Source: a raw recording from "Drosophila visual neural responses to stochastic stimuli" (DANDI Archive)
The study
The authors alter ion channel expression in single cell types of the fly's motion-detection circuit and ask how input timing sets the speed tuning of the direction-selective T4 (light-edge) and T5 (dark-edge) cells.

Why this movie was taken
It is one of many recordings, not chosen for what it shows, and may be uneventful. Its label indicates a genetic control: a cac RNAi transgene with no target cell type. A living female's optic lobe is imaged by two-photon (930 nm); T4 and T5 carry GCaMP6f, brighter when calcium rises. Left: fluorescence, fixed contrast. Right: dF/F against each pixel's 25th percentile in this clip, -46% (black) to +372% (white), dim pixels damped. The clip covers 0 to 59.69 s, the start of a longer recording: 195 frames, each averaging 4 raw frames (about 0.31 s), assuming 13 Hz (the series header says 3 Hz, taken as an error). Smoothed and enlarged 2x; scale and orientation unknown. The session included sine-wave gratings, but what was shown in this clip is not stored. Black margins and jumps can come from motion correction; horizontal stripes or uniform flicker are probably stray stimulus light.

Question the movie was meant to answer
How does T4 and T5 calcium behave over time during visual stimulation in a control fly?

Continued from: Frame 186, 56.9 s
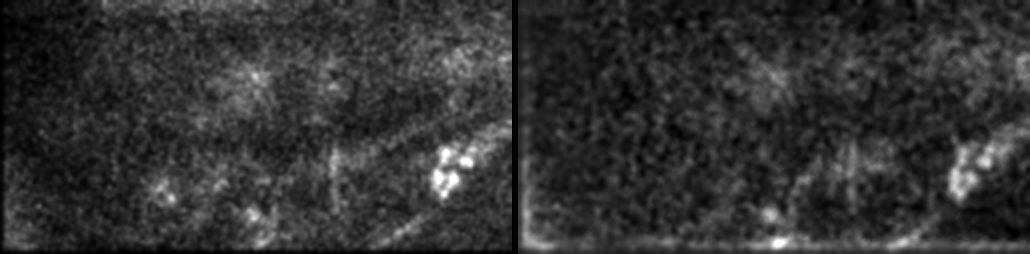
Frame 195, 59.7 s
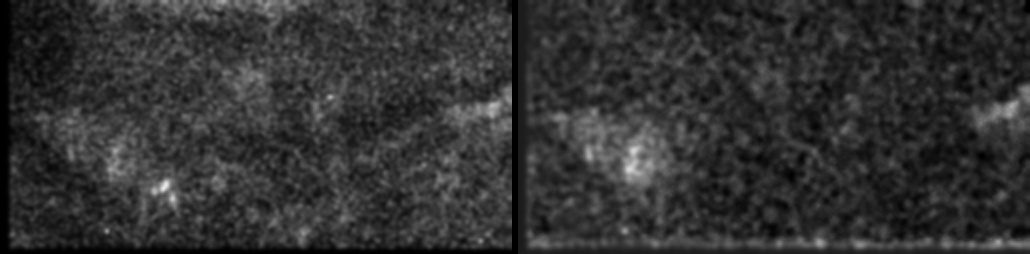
T4 and T5 replay the first response of the clip and then begin to sweep outward again. The dense cluster stays high through 57.8 s, while a nearer group along an oblique strand and an upper band join it from 57.2 s. The cluster fades by 58.5 s, but the nearer group lasts until 58.8 s with little displacement, so its cells probably received prolonged or repeated drive. The same groups lit and faded in the same order from 8.3 to 10.5 s, 48.6 s earlier, with nearly the same spots in the cluster. A repeating stimulus is therefore the likely driver, and the differences that remain are small ones in strength or plane.

Most neurites are near rest at 59.1 s, though the upper patch is still raised. At 59.4 s a compact patch rises beyond the compact bright structure, and by 59.7 s the activity there has broadened and moved toward that structure, as it did at 10.8 and 11.1 s. A stimulus is probably starting to cross the map outward, but the clip ends before it passes the structure. A band at the opposite edge strengthens at the same time and is not part of this front. The compact structure changes shape, so a depth shift may contribute.

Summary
T4 and T5 compare excitatory and inhibitory inputs from neighbouring points in visual space, so each depolarises most to motion in its preferred direction. Calcium then enters and GCaMP6f brightens. In this control, neurites mostly rested near baseline between discrete responses. A band and a cluster of spots rose almost together at 8.0 to 8.3 s and cleared by about 10.5 s. From 10.8 to 13.8 s activity passed from neurite to neighbour across the neuropil, past the compact bright structure and outward. A weak, local response followed at 16.0 to 19.7 s. A strong response at 23.4 to 25.5 s again moved outward. The responses starting at 32.3 and 45.5 s began at the opposite edge and swept inward past that structure, the first while a second group stayed active in place. From 56.6 s the first response was repeated almost exactly, 48.6 s after its first appearance, and a new outward sweep began at 59.4 s. A moving edge crossing retinotopic arrays, in a repeating sequence, probably explains the sweeps, though tissue movement altered individual spots.

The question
The movie answers this partly. T4/T5 calcium is episodic: local groups rise several-fold within one or two frames and usually clear within a few seconds, while sweeps recruit neighbours in turn, crossing a quarter to a third of the imaged width per second. The clearest evidence is 8.0 to 8.6, 10.8 to 13.5, 24.0 to 24.9, 32.6 to 34.8 and 45.5 to 47.4 s; 15.1 and 41.8 s show near-rest.

The large responses are very probably stimulus-driven. They repeat after 48.6 s, and four other control flies of this dataset show two sweeps one way at about 11 and 24 s and two the other way at about 33 and 46 s. The small local signals between them could be spontaneous. The stimulus is not stored, so neither direction selectivity nor speed tuning can be measured. T4 cannot be told from T5, depth shifts make amplitudes uncertain, and controls alone show nothing about the effect of cac knockdown.

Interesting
1. Activity travelled outward at about 12 and 24 s but inward at 34 and 46 s over overlapping tissue. A light offset, similar in the dark surround and in bright neuropil, rose around the first sweep of each pair and fell around the second, so each pair may be a light edge and then a dark edge. T4 would then dominate the first and T5 the second, given their known ON and OFF selectivity (PMC5582866). I am confident of the reversal, moderately of the edge polarity, and less of the cell assignment. Stimulus times and separate T4 and T5 labels would test it.

2. From 33.8 to 34.8 s one group travelled inward while a farther cluster lit up and stayed in place for over a second, re-lighting at 37.2 s. It could belong to another lobula plate layer or receive separate drive. Confidence is high for the contrast, low for the explanation. A single moving bar, with neuropil boundaries marked, would distinguish these.

3. The upper neuropil held activity in place at 8.6 to 10.5, 16.0 to 19.7 and 32.9 to 33.8 s, in differing patches, while lower neurites changed or swept. These cells may receive sustained drive or sample wider space, although depth shifts could contribute. Confidence is low to moderate. Receptive-field mapping with volumetric imaging and a calcium-insensitive reference label would test it.

